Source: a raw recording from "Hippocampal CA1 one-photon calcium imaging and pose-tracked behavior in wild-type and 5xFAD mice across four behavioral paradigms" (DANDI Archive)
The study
The authors imaged dorsal CA1 in freely moving mice with a head-mounted one-photon miniscope through a GRIN lens, in open fields and a contextual fear task, some with saline or the NMDA-receptor antagonist MK-801. The collection is meant for asking how CA1 cells represent place, movement, objects and context across days, genotypes and treatments.

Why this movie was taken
It is one recording of many, not chosen for what it shows. Wild-type male F36, 13 months old, explores a round 98 cm arena on day 1 of 3; he is in the MK-801 group but had no injection that day. GCaMP6s brightens as calcium rises in active neurons. Left: fluorescence, fixed contrast. Right: local dF/F above each pixel's 30th percentile, diffuse background removed, black 0 to white +45.2%; field-wide changes show only on the left. The clip covers 59.43 s from 569 s into the session: 178 frames, 10 raw frames averaged in each (about 0.34 s), 2.42 µm per pixel. Mean speed per 2 s is 1 to 19 cm/s, fastest at 2-8 s. Auto-scored rearing: 16.3-16.9, 24.6-25.1, 40.4-41.6, 49.2-49.7, 54.4-59.4 s. The video was already motion-corrected, with lossy compression; bleaching is uncorrected.

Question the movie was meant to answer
Which spots in the field change in brightness, when, and does this vary with the mouse's movement, rearing or arena zone?

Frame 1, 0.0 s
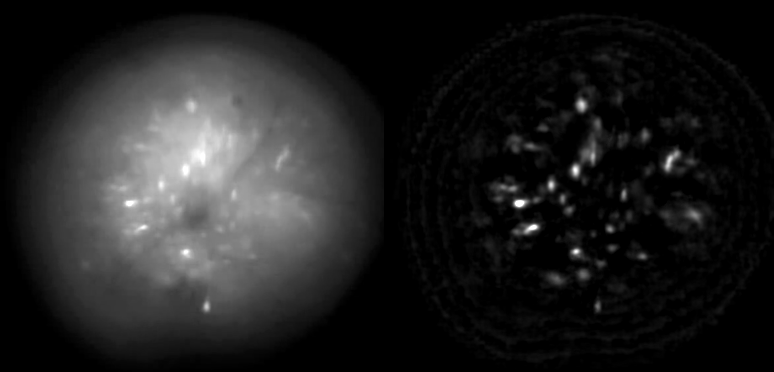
Neurons of dorsal CA1, probably mostly pyramidal cells, are being filmed through a GRIN lens while a wild-type mouse explores a round arena; the CAG promoter driving the sensor is not specific to pyramidal cells, so some interneurons may also be labelled. Each pyramidal cell receives CA3 and entorhinal input and inhibition from local interneurons. When it fires, often as a burst, calcium enters through voltage-gated channels and GCaMP6s brightens. The sensor rises within a few hundred milliseconds and fades over a second or more, so each spot reports recent firing rather than single spikes. In other work, many CA1 cells fire in restricted place fields, modulated by speed and behaviour. The clip asks which cells become active as this mouse runs, slows and rears; with no injection that day, it samples undrugged activity.

At the start, a sparse, scattered set of cells is already active: roughly two dozen compact spots stand above their own baselines, a few strongly, with silent tissue between them. Because they are lit in the first frame, their firing probably began before the clip, and one frame cannot say whether calcium is rising or decaying. Most spots are soma-sized; elongated ones may be overlapping cells, dendrites or lens-distorted somata. The broad glow is probably out-of-focus neuropil and deeper cells, and the dark streaks crossing it are probably blood vessels.

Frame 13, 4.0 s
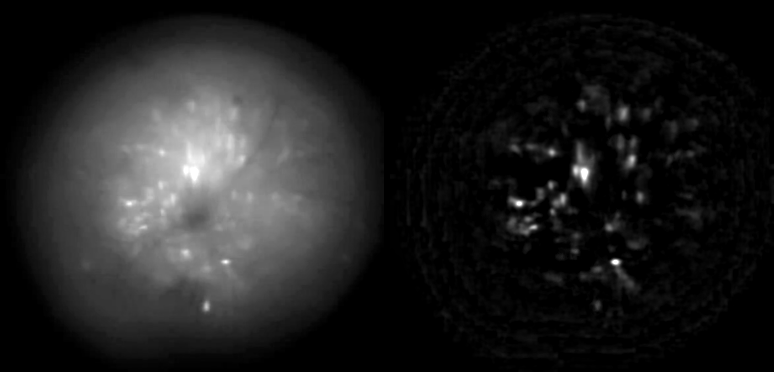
The active set of CA1 cells is turning over as the mouse enters its fastest stretch, which begins at 2 s. The elongated source on the right and the uppermost spot dim gradually over the first 2 s, so they were probably already past their firing peak at the start, with calcium being cleared and GCaMP6s unbinding.

New activity comes on faster. Two neighbouring cells just above the central dark patch brighten strongly between 2.7 and 4.0 s, along with a small group to their right. Below the patch, one cell goes from near baseline at 3.4 s to among the brightest at 4.0 s, as expected for a burst; the faint streak beside it may be a dendrite or a blurred neighbour.

The brightest cell on the left stays lit throughout, probably through repeated firing, since a single transient should have faded more. New place fields being entered or rising speed could each drive this exchange; one run cannot separate them.

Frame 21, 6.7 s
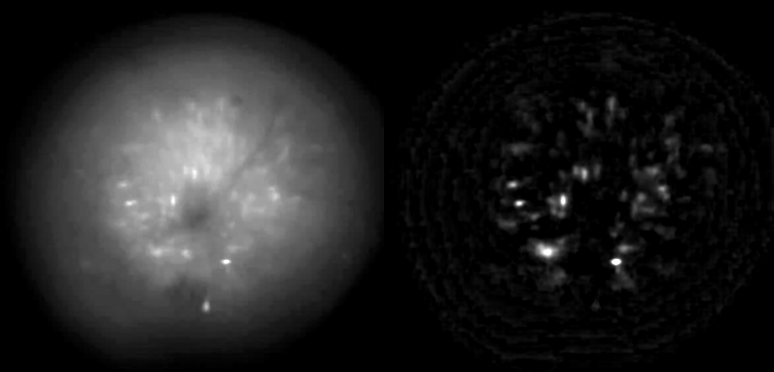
CA1 cells are taking turns within a single run: the active set keeps changing while the mouse stays in its fastest stretch. The pair above the dark patch fades steadily after about 4.4 s, as expected once firing slows and calcium is cleared. A cell at the patch's left edge jumps between 4.4 and 5.0 s, then declines over the next two seconds, a fast-on, slow-off burst transient.

By 6.0 to 6.7 s, a broad source at lower left, a cell just above the persistent left one, and a hazy group on the right come on. The haze probably combines several out-of-focus cells and neuropil.

These staggered onsets favour place-field crossings over one shared speed signal. The mouse is scored in the arena's centre zone from 2.2 to 6.4 s, so the last onsets fall close to its leaving the centre, but its finer path is unknown and this remains a guess. The bright lower cell stays lit, probably by continued firing, while the streak beside it weakens by 6.4 s; the streak is therefore not simply that soma's blur, but a dendrite or neighbour remains possible.

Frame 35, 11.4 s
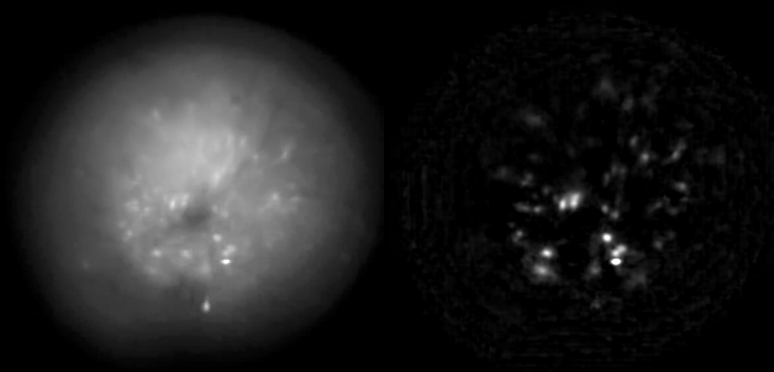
CA1 keeps handing activity from cell to cell after the fastest stretch ends at 8 s, as the mouse slows from about 14 to 5 cm/s; no rearing is scored here, so neither top speed nor rearing is needed for the turnover. The persistent left cell, already weakening from about 6 s, falls gradually to near background by 10.7 s, as expected once its firing drops and calcium is cleared.

Others start separately: a cell beside the lower bright one by 8.4 s, one at upper right that peaks near 9.1 s, and a third above the lower pair, bright by 11.4 s. At the dark patch's left edge, a neighbour lights by 8.4 s as the first cell weakens; both dim, then brighten together by 11.4 s, so they probably fired again.

The lower bright cell has stayed lit for over 7 s, too long for one transient, although display saturation may hide changes in its firing. The mouse has been in the middle zone since 6.4 s, which is too coarse to separate place fields from slowing or changing inhibition.

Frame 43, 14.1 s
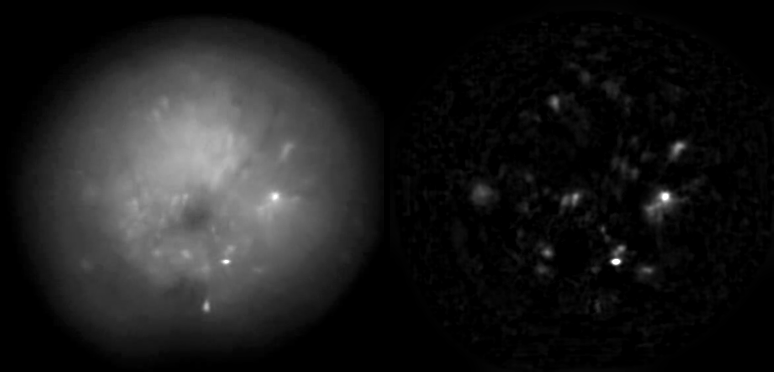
CA1 activity narrows to fewer strongly lit cells as the mouse slows to 2 to 3 cm/s, then moves to a new group, still before the first scored rear. The background glow falls by about 12% across the whole field from about 12 s, which probably includes less out-of-focus neuropil activity, although blood flow or focus could contribute. The pair at the dark patch's left edge fades gradually from about 12.4 s, and the lower-left cells fade with it, as expected when firing drops and calcium is cleared. The cell above the lower pair falls sooner, from bright at 11.8 s to faint by 12.4 s, so its firing had probably stopped earlier.

The elongated source at upper right strengthens from 12.8 s. A cell on the right rises sharply between 13.1 and 14.1 s, suggesting a strong burst or several in succession. Faint haze beside it was already present at 12.4 s, so it is not only that cell's scattered light; neighbours, dendrites or neuropil may contribute. An upper cell and a diffuse, probably out-of-focus source at far left also appear by 13.8 s.

The near-coincident onsets could reflect neighbouring place fields or shared input. The lower bright cell has now stayed lit for 10 s, so sustained firing or unusually slow calcium clearance is possible.

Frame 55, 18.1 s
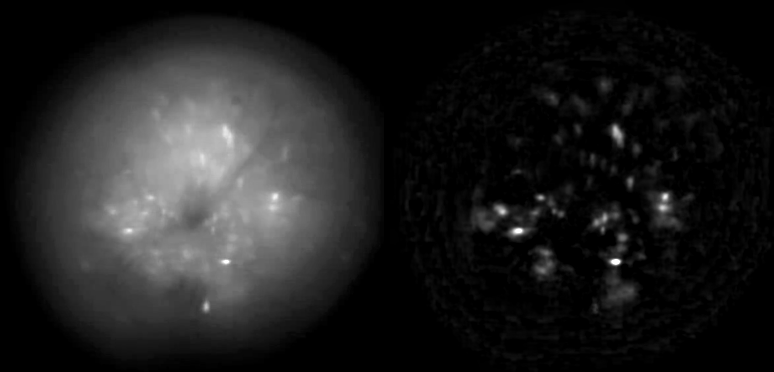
CA1 shifts from a quiet spell to broad recruitment around the first scored rear (16.3 to 16.9 s). Until 15.4 s few cells join, and the diffuse far-left source fades as its calcium clears. A lower-left cluster then brightens sharply by 16.1 s, about when the rear begins, so its firing may have started before the mouse rose. An elongated upper source follows by 16.8 s and peaks near 17.5 s.

The widest recruitment comes after the rear. Small groups on both sides of the dark patch appear by 17.5 s, and two cells farther left, one very bright, by 18.1 s. A neighbour just below the fading right cell also lights up, while the lower-left cluster declines.

Onsets spread over about 2 s argue against one synchronous burst. Rearing, a change of view or resumed movement could each contribute, and one rear cannot separate them. The lower bright cell, now lit for 14 s, shows no clear link to the rear, though saturation could hide one.

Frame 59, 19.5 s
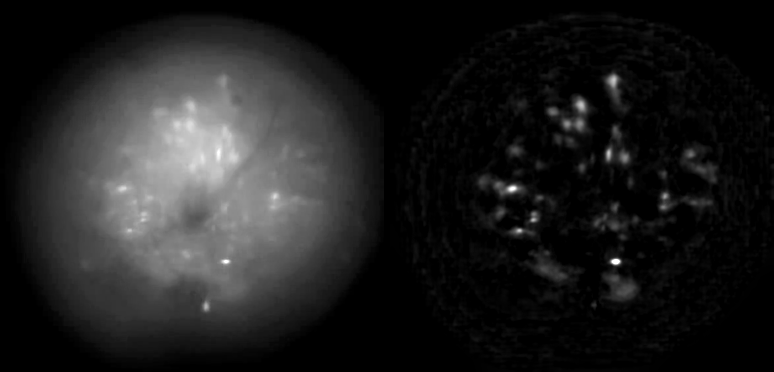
CA1 recruitment keeps spreading for more than two seconds after the rear ends, now mostly among upper cells, while the groups active just after the rear lose calcium. One upper cell and another at the top edge of the active region come on by 18.5 s and strengthen by 18.8 s, when an elongated cell above the dark patch also jumps from near baseline, as expected for a burst. Two neighbours below the first follow at 19.1 s, and a cell on the left rises from faint to very bright by 19.5 s.

Meanwhile, the very bright left cell from 18.1 s, the right-hand pair and the group at the patch's right edge fade gradually, probably through calcium clearance after reduced firing.

The upper onsets are close together but stepwise, so shared input is possible without a single synchronous volley. In other work, neighbouring CA1 cells often have unrelated place fields, so the clustering may be chance. The delay makes rearing alone a weak explanation; renewed movement or a changing view remains possible.

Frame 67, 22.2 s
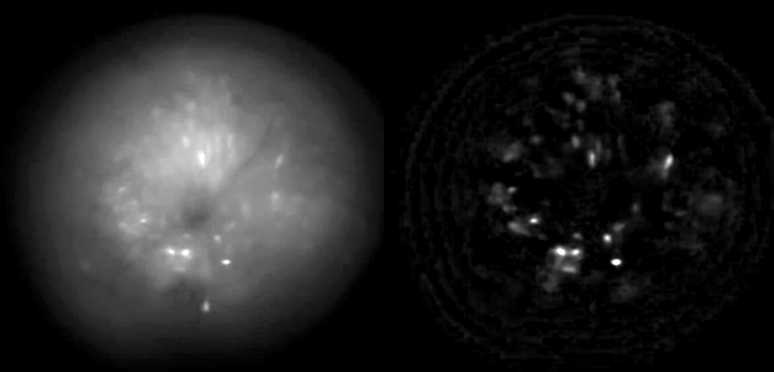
CA1 activity moves from the upper and left cells to a group below the dark patch as the mouse speeds up to 10 to 11 cm/s, about 3 to 6 s after the first rear and before the next. Three of these lower cells, at baseline at 19.8 s, are lit by 20.5 s. The rightmost keeps brightening to 20.8 s, while the other two weaken by 21.8 s, so shared input may have started them but their firing diverged. A cell beneath the middle one joins by 21.2 s, and its neighbour and another below follow strongly by 22.2 s.

Above the patch, one elongated cell brightens from 19.8 s as its neighbours fade. The upper cluster and bright left cell decline over about 2 s, consistent with calcium clearance. An elongated right-hand source rises between 21.8 and 22.2 s. The surrounding haze may be neuropil, though slight residual motion could contribute.

With no rear scored here, stepwise recruitment fits place-field crossings or changing input. The mouse clips the centre zone at 21.4 to 22.1 s, when the last lower cells and the right-hand source come on, but one brief pass cannot separate place from speed. The persistent lower cell remains lit.

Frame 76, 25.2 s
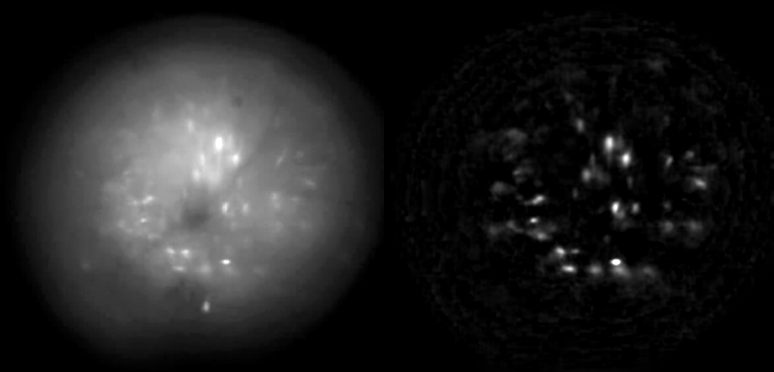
CA1 recruits a second broad set of cells around the next rear (24.6 to 25.1 s), but this wave starts before the mouse is scored as up. A cell right of the dark patch brightens gradually from 22.2 to 23.5 s, suggesting sustained or repeated firing. Its inner neighbour is strongly lit by 24.2 s, as is a cell on the left, so both probably began firing before the rear.

Two cells above the patch appear by 24.8 s, one still strengthening at 25.2 s, and several right-hand sources join them. Diffuse sources, probably out-of-focus cells, come on beside the persistent lower cell by 25.2 s. Meanwhile the elongated right-hand source and the pair below the patch fade over about 2 s, as calcium clears.

At the first rear the lower-left cluster led; here cells right of the patch do. That argues against one fixed rearing ensemble, although deceleration, place or a changing view around each rear could recruit different cells.

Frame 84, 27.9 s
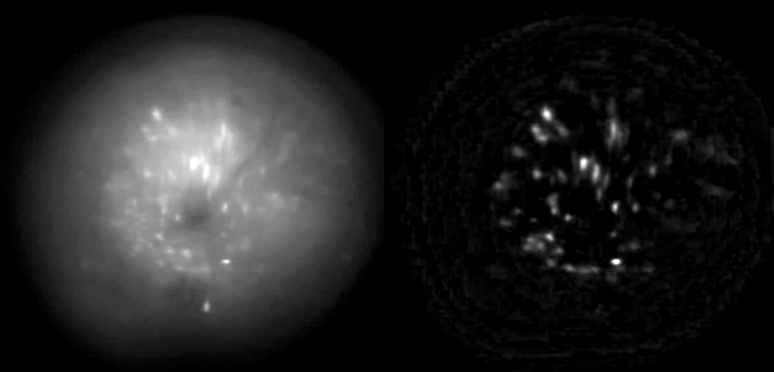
CA1 again passes activity through successive groups after a rear, as it did after the first. The inner cell right of the dark patch strengthens to 25.5 s, just after the mouse comes down, so its firing probably continued past the rear. It stays bright to 26.9 s, then dims. The upper pair and the diffuse sources beside the persistent lower cell fade sooner, consistent with calcium clearance.

New cells start in steps: a source left of the patch's upper edge by 26.2 s, two cells and a hazy cluster at lower left by 26.5 s, then an upper-left group between 26.9 and 27.5 s. By 27.9 s a cell just above the patch jumps from near baseline, suggesting a burst, while an elongated source higher up strengthens.

Late upper recruitment, about 2 to 3 s after each rear, could reflect a changed view or place. Faster movement is a weaker explanation here, because mean speed falls from 7 to 5 cm/s, whereas it rose after the first rear. Two rears are too few to establish a link, since similar turnover occurred without rearing.

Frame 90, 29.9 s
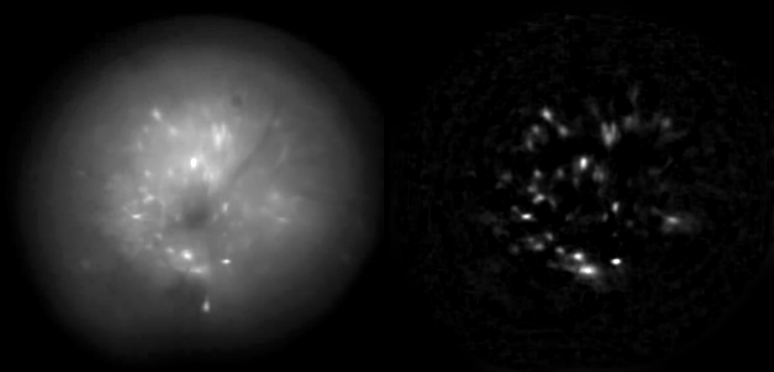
CA1 hands activity on again about 3 to 5 s after the second rear, with new cells starting one after another on opposite sides of the dark patch while mean speed stays near 5 cm/s. The cell just above the patch strengthens to 28.5 s, then weakens slowly. Its right-hand neighbour fades sooner, so the two probably stopped firing at different times.

A left-hand cell goes from faint at 28.9 s to very bright at 29.2 s, a burst-like onset, while a hazy source on the far right builds more gradually to 29.9 s. Two cells below the patch then jump from near baseline to bright between 29.5 and 29.9 s. That near-synchronous start suggests shared input or overlapping place fields, and the surrounding haze is probably scattered light or neuropil.

The elongated upper source resolves into two adjacent streaks by 29.5 s, so it probably contains at least two overlapping cells or processes. The background glow falls over the whole field from 28.2 s, not just above the patch. A drop this broad at steady speed could reflect lower neuropil activity, but blood flow or a focus shift fits as well.

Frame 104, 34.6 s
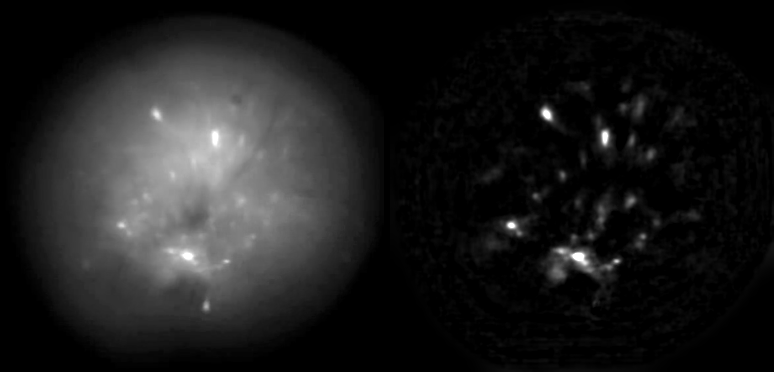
CA1 activity runs down to a lull and then restarts in a different set of cells, 7 to 9 s after the last scored rear, while mean speed stays at 4 to 6 cm/s. The left-hand cell, the cell just above the dark patch and the paired upper streaks fade by 32.2 s, as calcium clears, leaving mostly weak signals and a diffuse, probably out-of-focus source below the patch.

The upper-left cell then goes from weakly lit at 32.2 s to very bright at 32.9 s and stays bright, suggesting continued firing. A far-left cell and an elongated upper source are bright by 33.9 s. That source is centred nearly 20 µm from the nearer of the earlier paired streaks, so it may be a third cell rather than one of them. By 34.6 s one of the two lower cells that started near 29.9 s brightens again amid spreading haze, probably neighbours, neuropil and scattered light.

The persistent lower cell, lit since 4 s, has been dimming slowly since the late 20s and is at roughly half its plateau by 34.6 s, much slower than the roughly 2 s time constant of isolated transients here. Waning firing or unusually slow calcium clearance could each explain this. No rear or clear speed change accompanies the restart; it follows a brief pass through the centre zone (31.5 to 32.3 s), so place may contribute.

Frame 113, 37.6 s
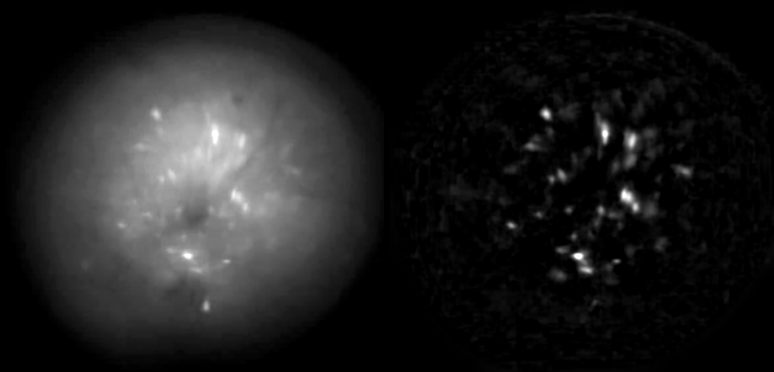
CA1's restart broadens into a fresh set of cells around the dark patch, at least 2.8 s before the next scored rear, so being up on the hind legs cannot be driving it. A cell at the patch's right edge jumps from hazy to bright between 34.6 and 34.9 s, then fades over about 2 s, a burst-like transient.

A cell right of the bright upper streak is strongly lit by 35.6 s, weakens by 36.9 s and brightens again by 37.6 s, so it probably fired a second time. Farther down, a cell right of the patch is bright by 36.3 s and its adjoining neighbour by 36.6 s. This short stagger could reflect overlapping place fields or shared input.

The upper-left and far-left cells fade gradually as calcium clears. Haze around the bright lower cell recedes too, leaving a distinct source beneath it, probably another cell. The upper background glow rises by 35.6 s, perhaps from neuropil and out-of-focus cells, though blood flow or focus could contribute.

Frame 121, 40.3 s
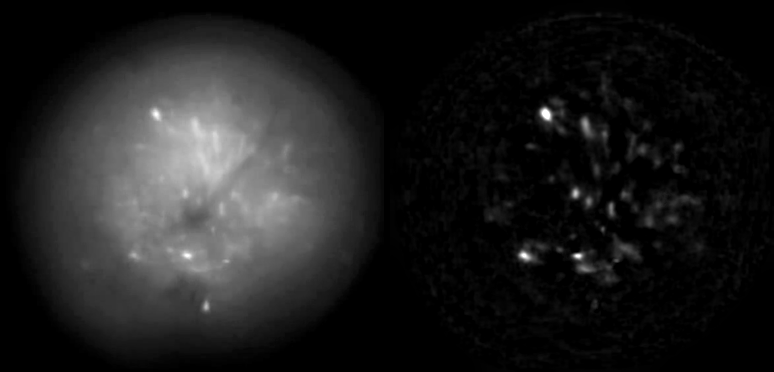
CA1 replaces the cells around the dark patch with another set in the last seconds before the third rear (40.4 to 41.6 s). The pair right of the patch, the bright upper streak and its right-hand neighbour all fade over about 2 s, as firing drops and calcium is cleared.

The upper-left cell reverses its decline, strengthening to 38.9 s and staying bright, which points to renewed firing. A lower-left cell jumps from faint to very bright between 38.6 and 38.9 s, a burst-like onset, and remains lit. A cell at the patch's right edge brightens more modestly by 39.3 s, then weakens. A separate upper streak, left of the fading one, builds from 40.0 s.

Two cells at the patch's upper edge come on only at 40.3 s, too close to the scored rear to say which came first. The lower-left cell starts about 1.5 s earlier, so it could follow the approach, slowing or place, but not being upright. Diffuse right-hand signal probably comes from out-of-focus cells or neuropil.

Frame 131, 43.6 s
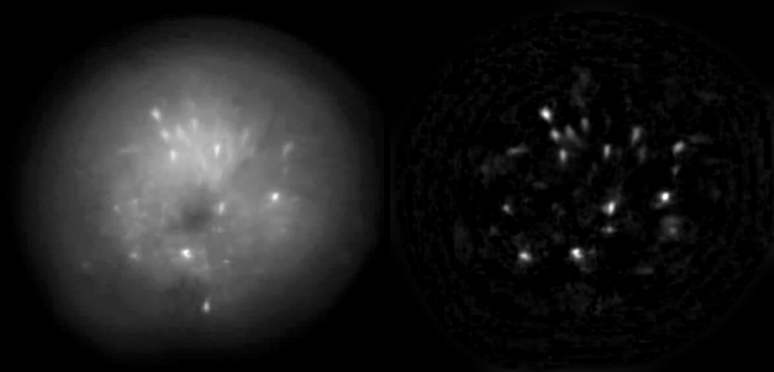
CA1 moves from a narrow active set during the third rear (40.4 to 41.6 s) to a modest new set as it ends. While the mouse is up, the bright cell below the dark patch strengthens to saturation by 41.0 s, a cell at upper right builds more modestly, and the pair at the patch's upper edge fades. The upper-left and lower-left cells stay bright through the rear and beyond, so their firing shows no clear tie to being upright.

At 41.6 s, as the rear ends, an upper cell above the patch jumps from near baseline, then declines after 42.3 s, a burst-like transient. Two right-hand cells appear by 42.0 s; the lower one strengthens to 42.6 s. The cell at the patch's right edge fires again by 42.6 s with an adjacent source, and an upper-left group joins by 43.0 to 43.6 s.

Only about 12 sources are lit at the peak of this set, against about 24 after the first rear, and the background glow falls throughout. The mouse is nearly stationary (about 1 cm/s) from 42 s, so renewed movement cannot explain these onsets; coming down or a changed view could. Similar restarts without rearing, and different leading cells each time, still argue against one fixed rearing ensemble.

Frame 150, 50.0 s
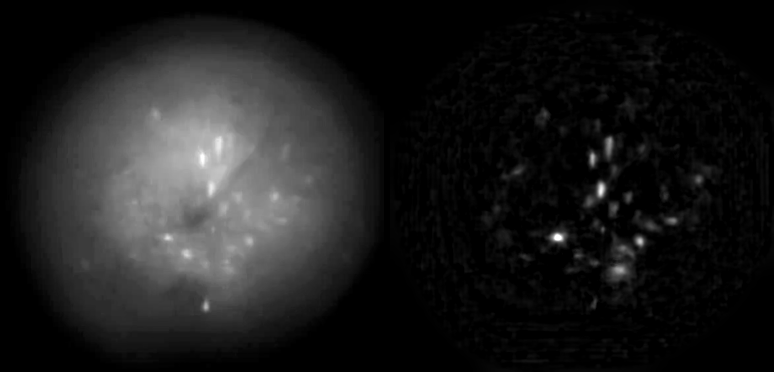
CA1 drops into its deepest lull so far while the mouse is nearly stationary (about 1 cm/s from 42 to 48 s) without rearing, then recruits a new set of cells around the fourth rear (49.2 to 49.7 s). The post-rear set fades over about 3 s as calcium clears: the upper-left group, the cell at the dark patch's right edge and the right-hand cell are weak by 47.0 s. The background glow falls with them. One exception is a cluster beside the bright lower cell, which appears by 45.7 s and lingers.

Diffuse sources on both flanks begin the restart by 48.0 s, as the glow recovers across the field. By 49.0 s, just before the scored rear, a cell at the patch's lower left has jumped from near baseline to the brightest in the field, with two upper streaks and several right-hand cells. Their firing therefore preceded being upright. The mouse was not slowing from a run, since mean speed rises only from 1 to 2 cm/s, so renewed movement, preparing to rear or place fits better.

By 50.0 s a cell at the patch's upper edge, another at lower right and a hazy, probably out-of-focus source below have joined. As at the second rear, this wave straddles the rear, so recruitment after coming down is not the whole pattern.

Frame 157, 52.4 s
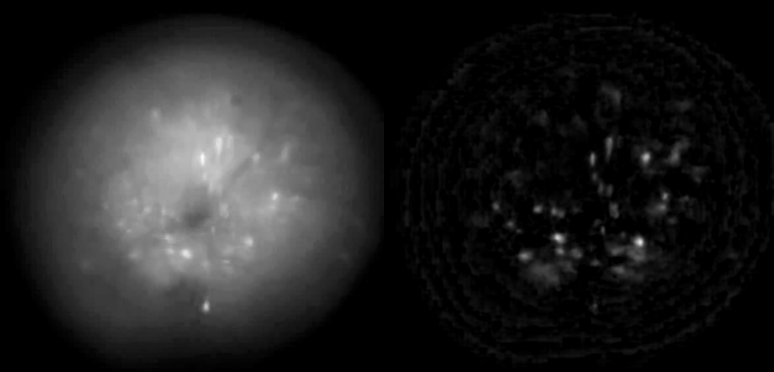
CA1 hands activity from the cells recruited around the fourth rear to new ones on both flanks, about 1 to 3 s after that rear and at least 2 s before the next. The bright cell at the dark patch's lower left and the upper streaks weaken by 52.4 s, and the hazy source below fades sooner, consistent with calcium clearance. The lower-right cell stays bright, probably through continued firing.

At the patch's upper edge, a second cell lights beside the first by 51.0 s, and the pair then fades together. A hazy right-hand group peaks near 51.7 s, while an upper-right cell emerges from faint haze and is bright by 52.0 s. Several left-hand cells and a diffuse, probably out-of-focus lower-left source join by 52.4 s.

Activity thus broadens after this rear too, though through staggered onsets. The background glow also rises, perhaps from neuropil, although blood flow or a focus shift could contribute.

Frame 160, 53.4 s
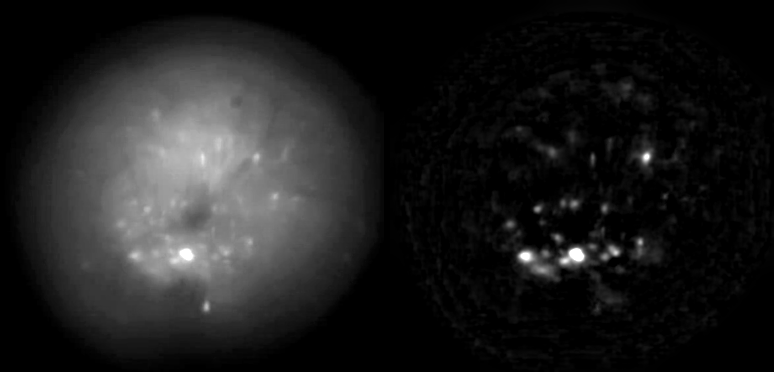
CA1 concentrates its strongest activity in cells below the dark patch, starting about 1.7 s before the last scored rear (54.4 s). The bright cell below the patch goes from weak at 52.4 s to very bright at 52.7 s and is saturated by 53.1 s. This points to an intense burst or several in succession, although saturation hides the peak. A lower-left cell, already faintly lit, surges in the same step and another cell to the right joins, so shared input or overlapping place fields are possible.

Smaller cells along the patch's upper edge strengthen by 53.1 s, as does the upper-right cell. Meanwhile the lower-right cell, the one at the patch's lower left and the upper streaks fade, consistent with calcium clearance.

The diffuse lower-left source contracts into a more compact patch, so some of its earlier haze was probably neuropil or out-of-focus signal. These onsets cannot result from being upright, but approach, slowing or place could contribute.

